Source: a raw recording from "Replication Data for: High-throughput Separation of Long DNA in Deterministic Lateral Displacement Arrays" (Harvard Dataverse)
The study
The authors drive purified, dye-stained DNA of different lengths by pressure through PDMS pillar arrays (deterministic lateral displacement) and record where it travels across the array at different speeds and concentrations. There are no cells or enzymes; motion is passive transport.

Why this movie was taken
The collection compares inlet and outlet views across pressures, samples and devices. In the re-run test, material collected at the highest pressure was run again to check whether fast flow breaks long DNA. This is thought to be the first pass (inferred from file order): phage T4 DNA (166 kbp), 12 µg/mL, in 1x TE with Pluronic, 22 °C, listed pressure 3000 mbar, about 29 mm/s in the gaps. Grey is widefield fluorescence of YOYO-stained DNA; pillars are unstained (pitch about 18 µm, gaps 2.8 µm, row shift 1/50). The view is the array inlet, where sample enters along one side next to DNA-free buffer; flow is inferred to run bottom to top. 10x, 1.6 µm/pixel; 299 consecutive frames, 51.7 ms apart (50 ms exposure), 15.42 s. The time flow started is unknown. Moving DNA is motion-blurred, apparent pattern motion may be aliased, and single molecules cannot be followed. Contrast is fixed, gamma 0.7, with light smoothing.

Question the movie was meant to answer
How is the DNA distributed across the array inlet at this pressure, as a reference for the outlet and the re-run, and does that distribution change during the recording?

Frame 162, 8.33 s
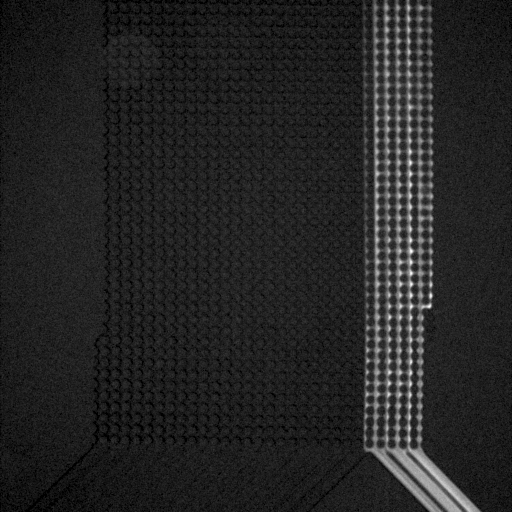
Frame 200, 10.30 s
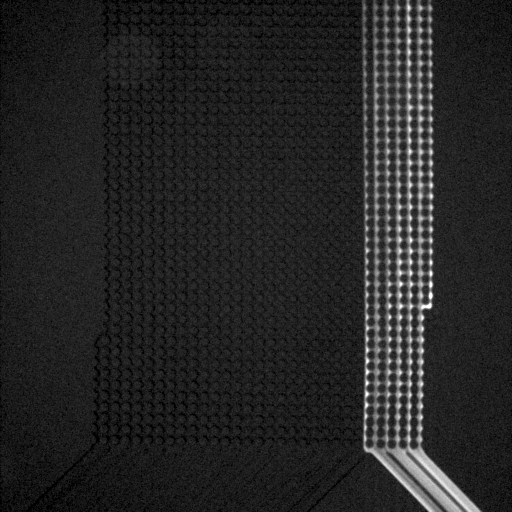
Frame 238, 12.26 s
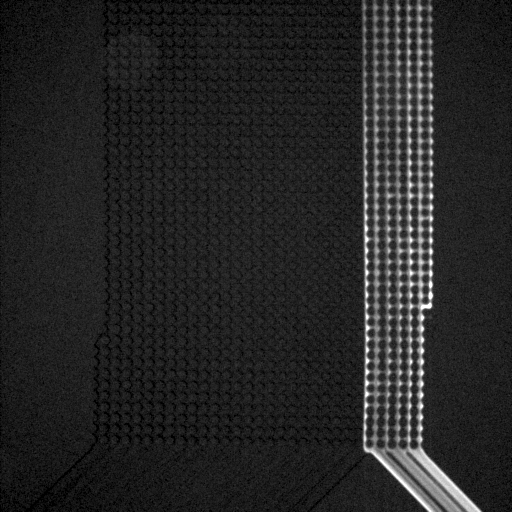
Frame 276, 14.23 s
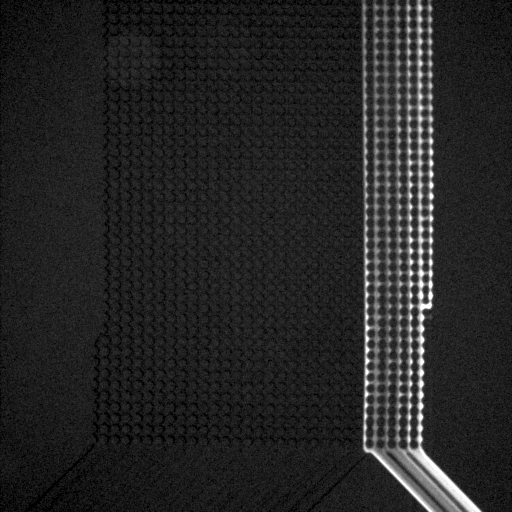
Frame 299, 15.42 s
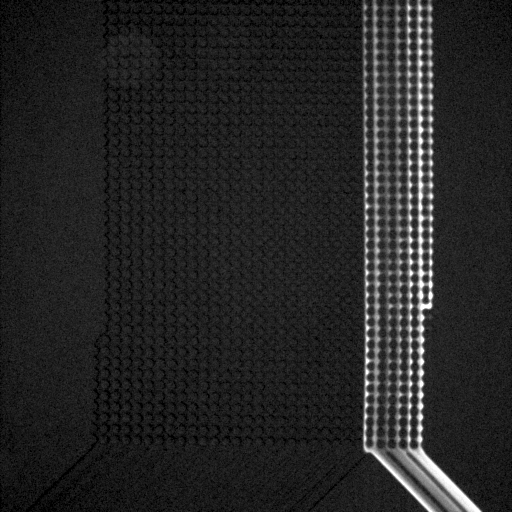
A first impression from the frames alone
DNA shifts to the outer walls of the feed while the centre loses signal and the total stays steady. Frames: after about 8.3 s the stripes on the two outermost feed walls keep brightening, while the central channel peaks and then loses about 30% between 10.3 and 15 s. Lanes in the array follow from the entrance onward. Simple late filling of slow wall layers would raise the margins to the level of the centre; it would not dim the centre or let the margins exceed it. Only walls shared by the whole group brighten strongly, so the cause probably lies in a common channel upstream. Inference: (a) a finite or non-uniform sample plug whose fast core is already being diluted while slow wall fluid still carries peak concentration; (b) retention on walls; (c) flow-driven migration of long flexible DNA. If (b) or (c), the array receives a sample already sorted by wall affinity or length before any pillar acts.

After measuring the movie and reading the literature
DNA feed turns edge-rich after flow starts
In one film of one flow start, the DNA entering the chip grew brighter along the outer edges of its feed and dimmer in the middle while the total changed little, but the film cannot say whether the DNA moved sideways or simply arrived unevenly mixed.

The cause cannot be tested here. This is one start-up event in one movie, with no control, repeat or view further upstream.

What is seen is solid. The device is still for 5.4 s, then shifts by 0.4 pixel by about 5.9 s, as expected if pressure came on, and DNA arrives from about 6.4 s. This is therefore a start-up transient. Over the next seconds the central feed channel peaks near 10.4 s and loses 29%, the inner left channel loses 37%, and both outer walls rise about threefold from 8.1 s, above anything the centre reached. The array inherits this. Between 10.4 and 15 s, 6 of 6 central lane measurements fall by 22-38%, 3 of 3 leftmost rise by 16-22%, and 5 of 5 right outer rise by 27-48%. These are the same few streams measured in three blocks, not independent events. The total changes by 2-7%.

Processing did not produce it: the pattern stays in raw grey values and in pixels that never clip. Gamma changes only the percentages. Clipping hides part of the wall rise. Widefield imaging sums over channel depth, so where in depth the DNA sits is unknown. The excerpt is the whole recording, but it ends before the profile settles.

Several measurements narrow the first reader's account. The shift is lopsided to the right. In the array the left outer lane overtakes the centre's peak in only 1 of 3 blocks, and in none once clipped pixels are left out. The dimmest late stream is the inner left channel.

Simple late filling from a uniform inlet is rejected: its model misses by several times the noise in 3 of 3 blocks, while a synthetic plug was recovered. But allowing each lane a fixed gain brings the misfit down to 2-3 times noise and yields part of the central fall. A plug followed by leaner fluid, already uneven across the stream, is thus a live rival.

My preferred reading, an inference, is uneven mixing upstream, perhaps with rinse buffer. Migration of long DNA would suit the nearly steady total, but the source expects lift away from walls and the asymmetry does not favour it. Retention in view is unlikely alone, because lanes not bounded by a wall also brighten.

The source text does not report it; Figures S2 and S3 could not be seen. The nearest paper opened, PMC10893274, already attributes stripes to concentration fluctuations plus viscoelastic focusing in inlet channels. Only the time course is left as new. The practical point is modest: this inlet view had not reached a steady profile, so it is a weak reference for the re-run.

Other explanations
(a) Plug followed by leaner fluid, with slow edges lagging.
- Laterally uniform inlet, about 3%. Rectangular-duct Poiseuille transport with any non-negative inlet history misfits: rms 0.032-0.039 against noise 0.005-0.009 in 3 of 3 blocks. A synthetic plug was recovered at rms 0.0044.
- Plug plus a fixed lateral offset, about 20%. A free constant gain per lane cuts the misfit to 0.014-0.022, about 2-3 times noise, and gives part of the central fall (lower block: fitted central end value 0.136 against data 0.108; right outer 0.300 against 0.333). This went against my first reading. The reader's option (a), a non-uniform plug, is therefore not excluded. The model ignores diffusion, bends and filters.

(b) Flow-driven migration of long DNA upstream, about 20%. For: very fast flow, nearly steady total, a same-group remark on viscoelastic focusing in inlet channels. Against: the source expects lift away from walls; asymmetry; no length, pressure or dilution control.

(c) Retention on walls, about 10%. For: walls rise late. Against: array lanes bordered by buffer or by other lanes also brighten, so the excess travels; Pluronic was present. Release further upstream is not excluded.

(d) Artefact (clipping, gamma, drift, fading), about 2%: see the checks in checks.

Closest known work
Nearest: PMC10893274 (opened by find only; same group, 2024). A figure caption says vertical stripes are "most likely a combination of sample concentration fluctuations together with viscoelastic focusing occurring in the inlet channels". Same: DNA stripes traced to inlet channels and the same two candidate causes. Left as new: only the time course in one event (edges up, centre down, total nearly steady).

PMC10603618 (opened by find): viscoelastic instabilities near the inlet, attributed to the channel-to-array step. Differs: waves in the array, not a feed profile.

PMC9611613 (source, opened): lift away from walls; instabilities of the displaced stream. It cites Kim 2012 on DNA migration in viscoelastic flow (not opened).

PMC6473764 (abstract only): stress-induced polymer migration in a simulated contraction.

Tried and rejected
- Plug with a laterally uniform inlet: rejected. Plug with a fixed gain per lane: fits much better, still 2-3 times noise; kept as a rival. A first model run failed numerically and was not used.
- Clipping and gamma: rejected with never-clipped pixels and raw grey values.
- Drift, repeated frames, fading: rejected.
- Wall adsorption in view as sole cause: disfavoured.
- Claim that both edges overtake the centre everywhere: narrowed to the feed and the right side of the array.
- Searches on DNA at walls and stress-induced migration gave no matching experiment among titles and abstracts shown.

